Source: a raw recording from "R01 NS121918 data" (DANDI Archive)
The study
The archive describes only raw calcium imaging from freely moving animals. A head-mounted one-photon miniature microscope records dorsal CA1 of the hippocampus in mice exploring a maze. Sessions are labelled before or after a manipulation; neither the manipulation nor the research question is stated.

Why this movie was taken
It is one recording of a collection, not chosen for its content. It is a 'post manipulation' session of an adult male mouse (subject 812, P177D). GCaMP6s brightens as calcium rises in active cells. Left: fluorescence, with a dark rim at the edge of the optical field. Right: the same field as local dF/F against each pixel's median in the clip, diffuse background subtracted, lightly smoothed, -0.6% (black) to +12% (white). Brain motion can also outline vessels there; faint concentric rings are an artefact. The excerpt is raw frames 156-1655 of 3938, 5 averaged per frame and binned 2x2: 300 frames, 0 to 59.8 s, about 0.2 s apart, assuming 25 Hz (uncertain). Motion and bleaching were not corrected. There is no scale, position or behaviour data, and no stimulus time is given; orientation may be rotated or mirrored.

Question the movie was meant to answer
None is stated; it can be asked whether, where and when local fluorescence changes in this field, and whether changes look like cell signals or motion.

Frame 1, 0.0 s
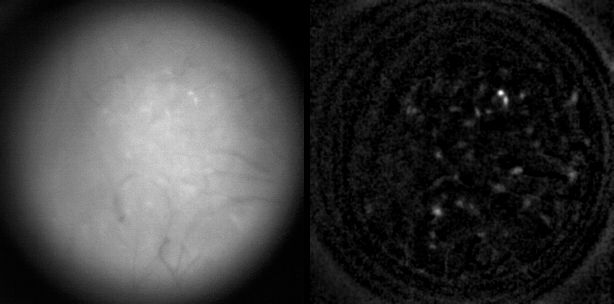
Dorsal CA1 pyramidal neurons, packed in a thin sheet, combine input from CA3 and entorhinal cortex and fire sparsely. In exploring mice, many are place cells that burst only in certain locations, held quiet elsewhere by local interneurons. Each burst opens voltage-gated calcium channels, and the calcium that enters binds GCaMP6s, whose signal rises over a few hundred milliseconds and decays over a second or more, so a bright cell reports recent firing rather than single spikes. The recording can show which cells become active and when, but with no position data or named manipulation it cannot tie them to place or treatment.

At this moment a small minority of cells appears active. Two compact neighbours in the upper centre are brightest against their own medians and also stand out in raw fluorescence, and a third lies below, near the looping vessel. Some ten to twenty fainter spots are probably weaker, decaying or out-of-focus cells. The diffuse glow is probably summed out-of-focus GCaMP and tissue fluorescence, against which blood vessels stand out because haemoglobin absorbs light. Faint streaks along the vessels more likely reflect slight brain displacement than firing. One frame cannot show whether any spot is rising or falling.

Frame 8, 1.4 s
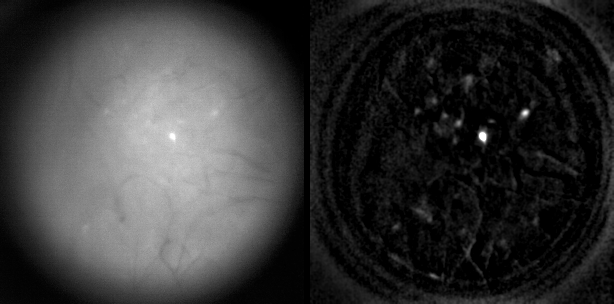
Activity passes from one small set of CA1 cells to another. The upper pair dims within about 0.4 s and is lost by 0.8 s, and a cell beside the right-hand vessels is bright only at 0.2-0.4 s. At 0.6 s a scattered group around the loop and the upper left lights up and is mostly gone one frame later. A central cell then appears at 0.8 s, close to the top of the dF/F scale at once. It stays in one place through 1.4 s and is the brightest point in raw fluorescence, as expected if a pyramidal cell fired a strong burst and loaded with calcium. A small neighbour flickers on and fades, while a cell to the upper right brightens from 1.2 s.

Such turnover would fit different place cells being recruited as the mouse moves, but its position is unknown. Some losses are faster than GCaMP6s usually decays, so the labelled time may run faster than real time. Paired bright and dark vessel edges from 0.6 s come from a sideways displacement of only about an eighth of a cell's width, which can outline vessels but cannot move cells out of their sites.

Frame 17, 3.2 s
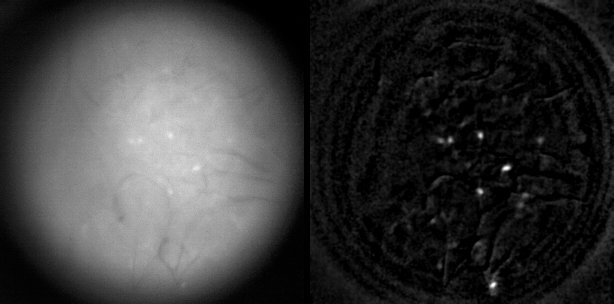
The central CA1 cell holds high calcium until 3.0 s, which fits a long burst or repeated spiking topped up faster than GCaMP6s can decay. Its dF/F is clipped, so any slow decline is hidden. The upper-right cell fades gradually from 1.6 to 2.4 s and then lingers, as expected when firing stops and pumps and exchangers clear calcium. A small cell beside the central one joins by 2.4 s. Through 2.8 s the tissue hardly moves and the diffuse glow is about 6% dimmer than in the seconds around it. The mouse was probably still, so the same cells kept firing; place cells can go on encoding location during immobility (PMC13400744).

At 3.0-3.2 s the active set changes. The central signal drops only at 3.2 s, the upper-right cell and the small neighbour are lost, and a pair to the left, two cells below and one near the lower edge appear. Most also show in raw fluorescence, so they are probably real cells. The changed vessel outlines mark a sideways shift of about a sixth of a cell's width, too small to hide or reveal cells. The mouse probably began to move, recruiting other cells.

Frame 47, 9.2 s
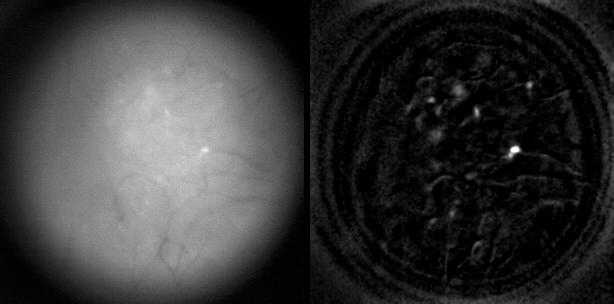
CA1 cells light up in the same order twice, the clearest sign so far that the turnover is neural. A left-central cell leads at 3.6-4.4 s, another left cell and one above the right-hand vessels follow near 5.0 s, and a group around and right of the loop is bright at 5.4-5.6 s. The left-central cell leads again at 6.0-6.6 s, the two middle cells return by 6.8-7.2 s and the loop and right-hand group at 7.6-7.8 s. Such ordered recurrence is expected if the mouse passed through the same place fields twice, although its position is unknown. Vessel outlines partly recur too, as repeated posture or gait would give, but the sideways shifts stay below about a fifth of a cell's width and fading cells dim without widening, so neither displacement nor defocus explains the losses. They are still quick for GCaMP6s, so labelled time probably runs faster than real time.

A cell beside the right-hand vessels comes on late in both runs and, the second time, stays bright from 7.4 to 9.2 s. From about 8.2 s the tissue is almost motionless and the diffuse glow drops about 8%, so the mouse had probably paused while this cell kept firing.

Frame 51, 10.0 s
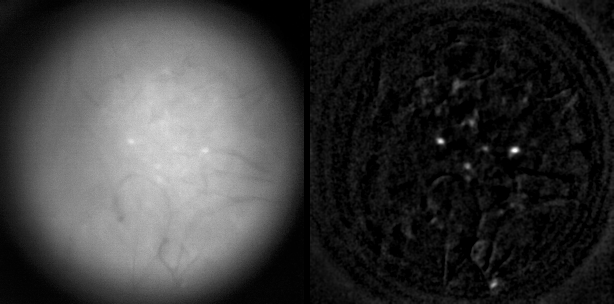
The CA1 cell beside the right-hand vessels keeps its calcium high throughout, standing out in raw fluorescence and holding its place. Continued spiking is the likelier reason, since it has now been bright for over two labelled seconds while other cells came and went; clipping hides any slow decline. Its fainter neighbour dims by 9.6 s, either as calcium clears or as overlapping light shifts.

Other cells are briefer. An upper-left cell peaks at 9.4 s and dims over the next two frames, a plausible small transient although it falls quickly for GCaMP6s. Two cells near the lower right vessels emerge at 9.6 s, strengthen at 9.8 s and almost vanish at 10.0 s. A lower-edge cell appears at 9.8 s and persists.

At 10.0 s a left-central cell is suddenly bright in raw fluorescence too, while several upper cells fade and vessel outlines weaken or change. The diffuse glow begins to recover at the same time, as it did when movement resumed at 3.0 s, so the quiet spell is probably ending. The tissue shift is under a tenth of a cell's width per frame, so these are better read as cells starting and stopping than as cells carried in and out of view.

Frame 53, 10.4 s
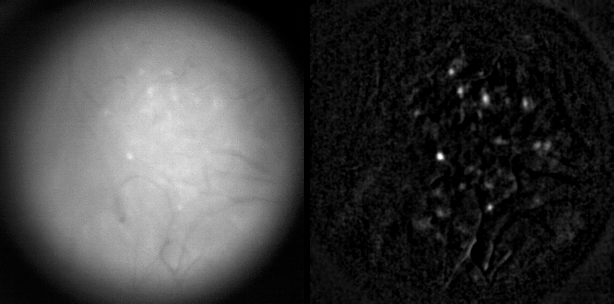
One set of active CA1 cells gives way to another as tissue movement resumes. The right-hand cell and the left-central cell both dim in place by 10.2 s, and by 10.4 s both are gone. Neither spot widens as it dims, so they lose calcium signal rather than drift out of focus, although the fall is quick for GCaMP6s and labelled time may be compressed. The right-hand cell held its signal through the quiet spell and lost it as that spell ended, as a place cell would when the mouse leaves its field.

A different set then stands out at 10.4 s: several upper cells, one among the lower vessels, and a very bright cell just below the vanished left-central one. This last is the same cell that opened the two earlier runs near 3.8 and 6.2 s, so the sequence is probably starting a third time. Several of these cells also show in raw fluorescence. Vessel outlines change most at 10.4 s, but the tissue moves only about a fifth of a cell's width, so new firing is likelier than a change of view; skipped time could still make the step look abrupt. Two faint neighbours by the right-hand vessels may carry over from 10.2 s.

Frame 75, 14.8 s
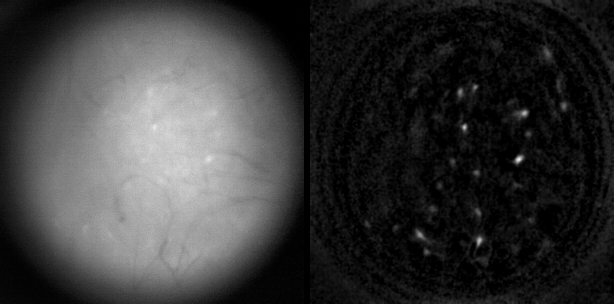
The ordered sequence of CA1 cells runs a third time and then starts a fourth. After the left-central cell (10.4-10.8 s), a cell at the top of the vessel loop is bright at 11.0-11.2 s, and by 11.8 s about five others to its right and below stand out, also in raw fluorescence, including those that closed the runs at 5.4-5.8 and 7.6-7.8 s. Vessel outlines are weak then, so sideways motion cannot explain the group. Three repeats in one order fit repeated passes through the same place fields.

At 12.4-12.6 s that group is lost and mostly lower cells are bright. Vessel outlines are the strongest of the interval, but the shift is only about a quarter of a cell's width and several lower cells hold their sites as it grows and relaxes, so most are probably real; some brightness at the vessel fork is edge.

At 13.6-14.0 s the left-central cell returns with a compact group of four below the loop's top, the loop-top cell follows at 14.0-14.4 s and a cell by the right-hand vessels from 14.2 s, in the order seen at 6.0-6.8 s. The later right-hand group does not follow this time. By 14.8 s scattered, mostly weaker cells remain, a loss still fast for GCaMP6s.

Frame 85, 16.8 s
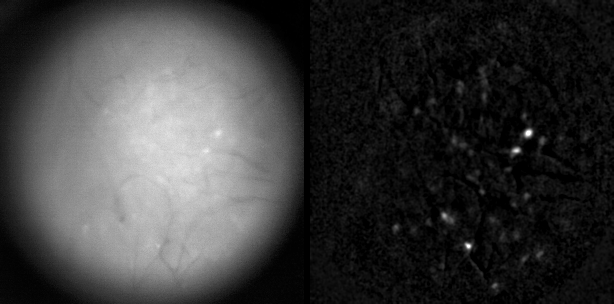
CA1 cells now rise and fall on individual schedules while the tissue is nearly still, good evidence for separate bursts. A central upper cell already active at 14.8 s brightens by 15.2 s, stays high in place through 15.8 s, dims by 16.2 s and is lost at 16.4 s. Within the vessel loop, a lower cell peaks at 15.2-15.4 s and fades over the next 0.8 s, while its lower-left neighbour declines more gradually, as expected when firing stops and calcium is cleared. The cell beside the right-hand vessels almost vanishes by 15.4 s, then is strongly bright at 15.8-16.2 s as others hold or fade; with the tissue so steady this is probably a fresh burst, although its first dimming is fast for GCaMP6s. The diffuse glow is about 6% dimmer, as in the quiet spells at 1-3 and 8-10 s, so the mouse has probably paused again.

From 16.4 s vessel outlines return and the active set switches. By 16.8 s two cells above those vessels and one near the lower vessels dominate, also showing in raw fluorescence. Displacement stays under a tenth of a cell's width, so it did not reveal them. The lower of the pair is the neighbour of the 15.8 s cell, at the site that was bright at 7.4-10.2 s.

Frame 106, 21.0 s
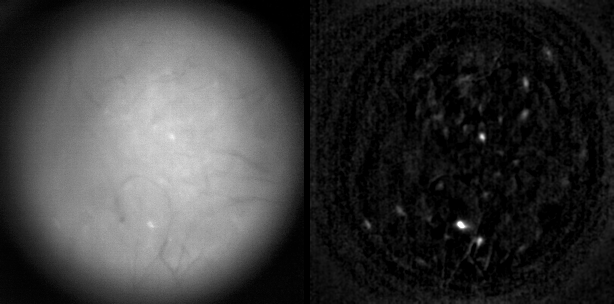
CA1 cells turn over at nearly every sampled moment, but small ordered groups return, which points to repeated firing. At 18.4-19.2 s a cell inside the loop, the left-central cell and one right of the loop are active together, as at 13.6-14.0 s. A faint upper-right pair seen at 17.6 s returns at the same places at 20.8-21.0 s with similar vessel streaks, but displacements here stay below a fifth of a cell's width and fading cells do not widen, so tissue position is unlikely to decide which cells are seen.

An upper central cell brightens at 19.8 s and the loop-top cell at 20.0 s. The two touching cells at the right-hand vessel tip follow, also in raw fluorescence: the upper leads at 20.0 s, both are strong at 20.2-20.4 s, and the lower outlasts it at 20.6 s, so they are separately active neighbours. Their loss by 21.0 s is quick for GCaMP6s, so labelled time may be compressed.

A cell near the lower-left edge holds its place, brightest at 17.6 and 18.8 s, which could reflect repeated bursts. By 20.8-21.0 s the loop cell of the 15 s quiet spell and the central cell of 1-3 s are bright as the diffuse glow dips, which suggests another short pause.

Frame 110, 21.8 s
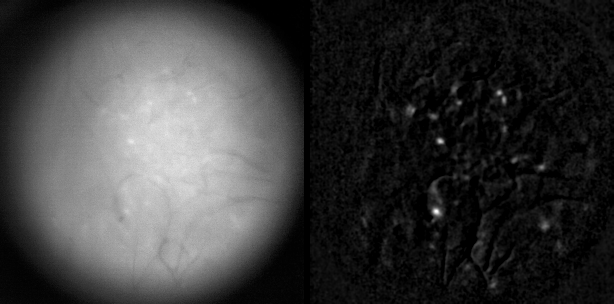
One set of CA1 cells loses signal while another gains it over about 0.6 s, stepwise rather than all at once. The very bright loop cell holds through 21.2 s, then weakens in place and is lost by 21.8 s. Calcium clearance would produce that graded fall, but it is fast for GCaMP6s. The central cell fades by 21.4 s, when a left-central cell appears; it brightens by 21.6 s and holds its site through 21.8 s, also in raw fluorescence, as expected after a burst. The diffuse glow recovers as the first pair of cells fades, so a brief pause was probably ending and the mouse moving on.

The paired cells at the right-hand vessel tip return at 21.4-21.6 s and largely vanish by 21.8 s, too briefly for GCaMP6s unless labelled time runs fast. A cell at the loop's left side strengthens at 21.8 s beside a newly bright vessel edge; the shift is under a fifth of a cell's width, so the edge may add a little to its rise but does not create it.

The faint upper-right pair outlasts the lower-vessel streaks seen at 21.0 s, which fade by 21.2 s, so the pair's visibility does not depend on them.

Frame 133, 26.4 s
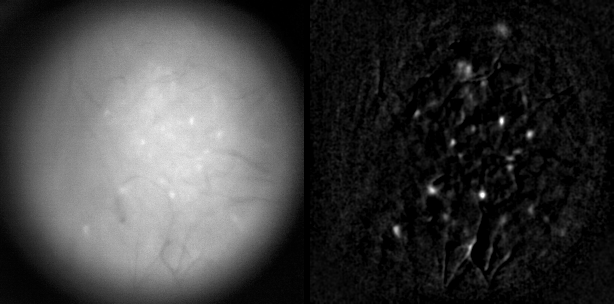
A strong co-activation of CA1 cells is the clearest event here, and it repeats an earlier order. The loop-top cell brightens at 23.0-23.2 s and the touching pair at the right-hand vessel tip follows, its upper member slightly ahead; the lower member then outlasts it, as at 20.0-20.8 s. At 23.4 s an upper central cell, the pair and the loop-top cell are all bright, also in raw fluorescence. The vessel pattern differs from that at 20.0-20.4 s, so these cells return without a matching tissue position. Repeated passage through neighbouring place fields is plausible. By 24.0 s only the pair's lower cell is still strong at its site; the others drop fast for GCaMP6s but without widening, so defocus is unlikely.

An elongated upper-left cell behaves like a calcium transient: it holds its place from 21.8 s, is stronger at 23.4 s, and is lost by 24.8 s. The left-central cell returns at 23.6 s and the loop's left cell by 24.0 s, probably from renewed firing.

Activity is mostly sparse and weak at 24.8 s. By 26.4 s scattered cells are bright, several also in raw fluorescence, so they probably hold calcium; the strong vessel outlines reflect a shift well under a quarter of a cell's width.

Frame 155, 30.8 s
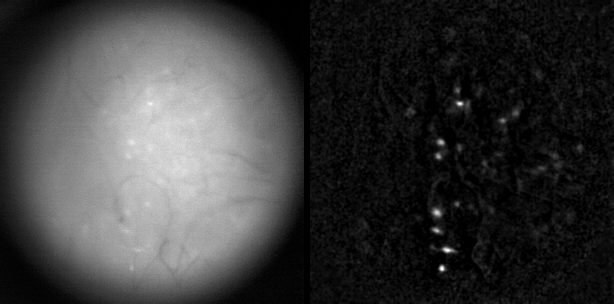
Active CA1 cells still turn over quickly, but several hold their sites across tissue shifts, which makes real calcium signals there more likely. The lower cell at the tip of the right-hand vessels is strong from 27.2 to 27.8 s, also in raw fluorescence, although strong vessel outlines weaken meanwhile. It has probably burst or kept spiking. It then declines in steps at 28.0, 28.2 and 28.4 s without widening, as expected when calcium is cleared, so its absence at 28.6 s is not the work of the returning outlines.

The left-central cell that opened the earlier sequences is very bright at 28.4-29.2 s, and a cell near the right edge of the field joins at 28.8 s. At 29.4 s the left-central cell is weaker and joined by a neighbour just above and a third cell to the right. The upper cell of this pair persists through 30.0 s, and both are visible at 30.8 s, so the lower one has probably fired again.

At 30.6-30.8 s an upper central cell and a chain of four along and below the loop's left side are newly strong, also in raw fluorescence. Weak vessel outlines favour shared bursting over sideways displacement. Sideways stretching of some of these spots may be motion blur.

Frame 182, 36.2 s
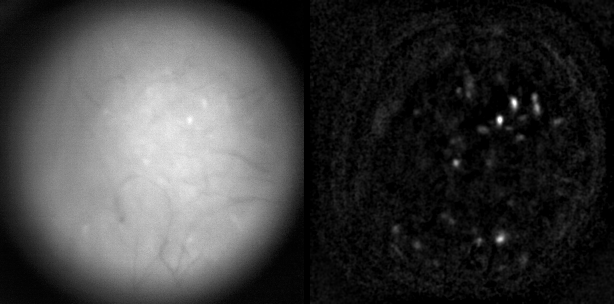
A small set of CA1 cells returns in order. The chain along the loop is lost by 31.6 s; an upper cell of 30.8-31.0 s is followed by a very bright upper central cell at 31.4-31.6 s, with two weaker cells to its left, the lower of which was the upper member of the 30.8 s left-central pair. After sparse activity at 32.6 s, the lower cell at the right-hand vessel tip is very bright at 33.0-33.4 s. The two left cells are visible again at 33.6 s, the upper cell at 34.0-34.2 s and the upper central cell at 34.4 s at its own site, while a cell to the right keeps its place through both moments. Repeated firing in order is likelier than a chance return of view, because vessel outlines are fairly weak and vary over these moments.

At 35.2 s vessel outlines become strong, but the set had already gone: the upper central cell fades in place from 34.4 to 35.0 s without widening, as calcium clearance would give, although fast for GCaMP6s. Displacement therefore did not remove it. By 36.2 s the outlines have mostly weakened and a new upper-right cluster and one lower-vessel cell are bright. The strongest also show in raw fluorescence, which fits recent bursts.

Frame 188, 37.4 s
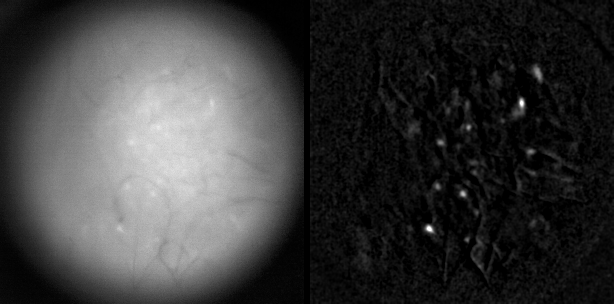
CA1 cells rise and fall in an overlapping sequence at fixed sites, which looks like separate bursts. The upper-right cluster dims in place by 36.4 s and is mostly lost by 36.6 s. The lower cell of the touching pair at the right-hand vessel tip appears at 36.4 s and is very bright by 36.6 s; the upper one follows at 36.8 s, the reverse of their order at 20.0 and 23.0 s, supporting two cells with their own firing. A lower-edge cell peaks at 36.6 s and an elongated upper-left cell at 36.6-36.8 s. At 36.8 s the active set resembles that of 23.4 s although the vessel pattern does not, so the same cells are probably firing again.

The pair fades together by 37.0 s and is lost at 37.2 s, fast for GCaMP6s. A new set, including an upper-right cell and several in and along the loop, appears at 37.2 s, also in raw fluorescence. This is the largest single turnover of active cells so far, yet the tissue moves almost not at all at that step, so displacement cannot be the cause; either real intervals are longer than labelled or some time was skipped.

Most of the new cells hold their sites at 37.4 s despite suddenly strong outlines, so the displacement did not create them.

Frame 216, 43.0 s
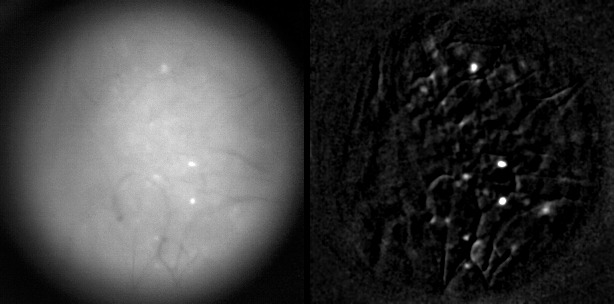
CA1 activity settles into a steadier set, passes through a short ordered sweep, and settles again. At 38.4 s an upper central cell and a loop cell are very bright, also in raw fluorescence. The upper cell dims in place by 39.2 s, a fall compatible with calcium clearance, but the loop cell stays strong until 40.0 s, so it probably kept spiking. About eight others have joined by 39.2 s. Motion is low and the diffuse glow about 4% dimmer, so the mouse has probably paused. By 40.2 s the central cell of 1-3 s dominates again.

At 41.0-41.2 s a chain of cells forms an arc above the loop, and the pair at the right-hand vessel tip follows at 41.4-41.6 s, upper cell first. This staggered order fits successive bursts. The loss by 42.0 s is fast for GCaMP6s.

A cell to the right of the loop, visible at 42.0 s, is much brighter at the same site from 42.2 s, another above it turns on at 42.4 s, and a top cell at 42.8 s, as expected from separate bursts. The strong outlines follow the largest displacement of the clip, about two-fifths of a cell's width at 42.2 s. It could exaggerate some edges, but these compact cells switch on at different times and stay in place as it relaxes.

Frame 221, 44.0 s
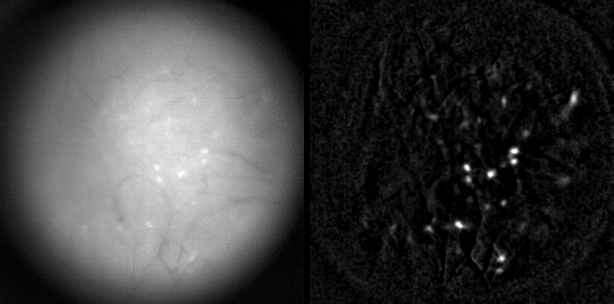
The set of active CA1 cells is replaced over about 0.6 s, in staggered steps. The two cells right of the loop hold their sites through 43.4 s and are still bright at 43.6 s as vessel outlines begin to weaken, so the gains at 43.0 s were not just displacement. By 44.0 s the lower one has faded in place and the upper is nearly gone. The top cell had already dimmed from 43.2 to 43.6 s. Calcium clearance would give such graded falls, but these are fast for GCaMP6s.

A central upper cell is faint at 43.4 s, very bright by 43.6 s and lost at 44.0 s, a burst-like onset with too quick an end unless labelled time runs fast. The touching pair at the right-hand vessel tip returns with the lower cell slightly ahead at 43.6 s and both strong by 43.8-44.0 s. The upper cell led at 20.0, 23.0 and 41.4 s, so their order is not fixed, as expected of two neighbours with overlapping but separate firing.

At 44.0 s cells between these sites, inside the loop and by the lower vessels appear together, most also in raw fluorescence. Outlines are weak and fading cells do not widen, so shared or successive firing is the better explanation.

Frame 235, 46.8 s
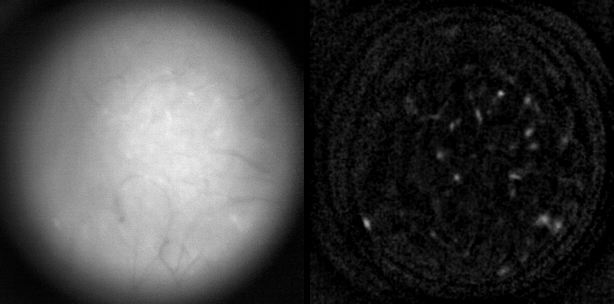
Two CA1 cells, one central and one to its left above the loop, probably burst repeatedly through the first 1.4 s. Both hold their sites and are very bright at 44.8-45.0 s and again at 45.4 s. They dip at 44.4 s, as vessel outlines strengthen, but also at 45.2 s when the outlines are weak, so displacement is not needed to explain the dips. Upper central cells join in turn, one at 45.0 s, its neighbour by 45.2 s and a third in their row at 45.4 s, also in raw fluorescence and with weak outlines, so a small group bursting in quick succession is plausible. The pair at the vessel tip fired before this group, whereas at 41.0-41.6 s the arc came first; a different route or direction of travel could do that, but this is a guess.

By 45.8 s only faint traces remain at several of these sites, too fast for GCaMP6s unless real intervals are longer than labelled. Weak outlines and unchanged spot widths argue against displacement or defocus.

A cell above the right-hand vessel tip is more individual: faint at 44.0 s, bright at 44.8-45.0 s, dim by 45.2 s and very bright again at 46.2 s, before the outlines strengthen at 46.4 s. Repeated bursts fit. At 46.8 s it is weaker, and cells toward the lower edges dominate.

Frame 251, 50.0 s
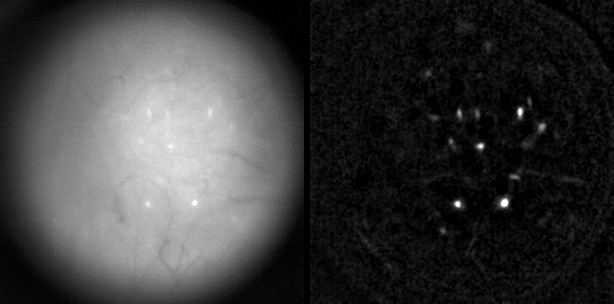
CA1 cells near the loop and to its right show some of the movie's clearest in-place rises and falls. The left-central cell above the loop's left side, the one that opened the early sequences, is faint at 46.8 s and very bright from 47.0 to 47.8 s while very strong vessel outlines come and go, so displacement does not explain it. The loop-top cell is bright at 47.8-48.4 s, nearly lost at 48.8 s and very bright again at 49.0-49.4 s, so it probably burst twice; the second spot is broader, so a touching neighbour may contribute. Two cells to its right, faint at 48.4 s, strengthen in place with the second burst, another joins between them and one appears below. The group resembles that of 11.8 s, which also came after the left-central cell. Most dim at fixed sites by 49.4 s. Weak outlines favour shared firing over sideways motion.

An upper-right cell new at 49.4 s persists at 50.0 s. By then the loop-top cell is lost and three other strong cells, also bright in raw fluorescence, dominate. The one inside the loop strengthened at its own site, dim at 49.4 s and bright from 49.6 s. Tissue movement is slight here, so this switch is probably new firing.

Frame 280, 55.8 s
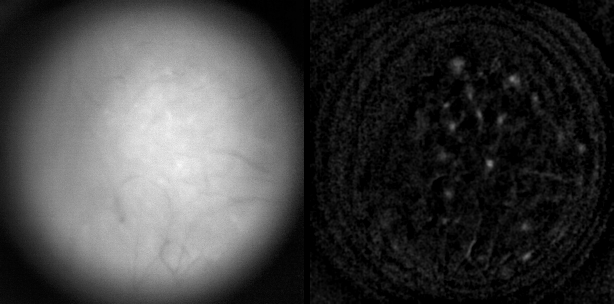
One CA1 cell to the right of the loop gives the movie's longest steady signal, so it probably kept spiking or fired repeatedly. It is the cell that was bright at 42-44 s. It stays very bright at one site from 50.2 to 54.0 s, also in raw fluorescence, dips at 54.2-54.4 s, recovers by 54.8 s and fades stepwise to nothing between 55.2 and 55.8 s, as calcium clearance would give. Clipping hides smaller changes. The cell inside the loop dims in place until 52.0 s, a pace that fits calcium clearance.

The tissue is nearly still from 50 to 54 s and the diffuse glow about 5% dimmer, so the mouse had probably paused and the other changes are hardly mechanical. A central cell peaks at 51.0-51.2, 52.0 and 53.4-53.6 s, falling almost to baseline at 51.8 s, which fits repeated bursts. An elongated upper central cell is strong until about 51.0 s, missing at 52.0 s and back at 52.8 s.

At 54.2 s tissue movement resumes and a compact central group lights up, still present at 54.8 s; one occupies the site of a cell bright at 50.0 s. By 55.8 s that group and the long-lasting cell are mostly lost, leaving weaker spots, as expected if the mouse moved off and different cells took over.

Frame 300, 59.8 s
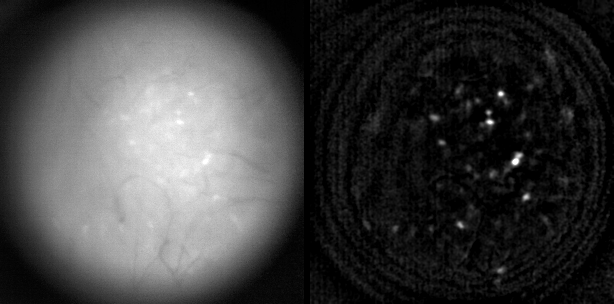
Small sets of CA1 cells fire again in the same order, the best-matched recurrence of this interval. An upper central cell is very bright at 56.2-56.6 s and the lower cell of the touching pair at the right-hand vessel tip follows at 56.8 s. The same upper central cell returns at 58.4-59.2 s and the same lower cell follows at 59.4 s, an order also seen at 36.2-36.6 s. This fits repeated passage through two neighbouring place fields, although position is unknown.

Other cells rejoin at their own sites. At 57.2 s another upper central cell, two left-central cells and the pair are visible together. Most dim in place by 57.8 s, the pair's lower cell fires again alone at 58.0-58.2 s, and all five are visible at 59.8 s; the upper cell and the pair are very bright, also in raw fluorescence. Displacement stays below a seventh of a cell's width and fading cells do not widen, so a return to one focal depth is a poor explanation. The losses remain fast for GCaMP6s, so real intervals are probably longer than labelled.

Over the clip, fixed sites that recur in a set order support real calcium signals in sparse cells; how long each burst lasted is uncertain because the clock is.

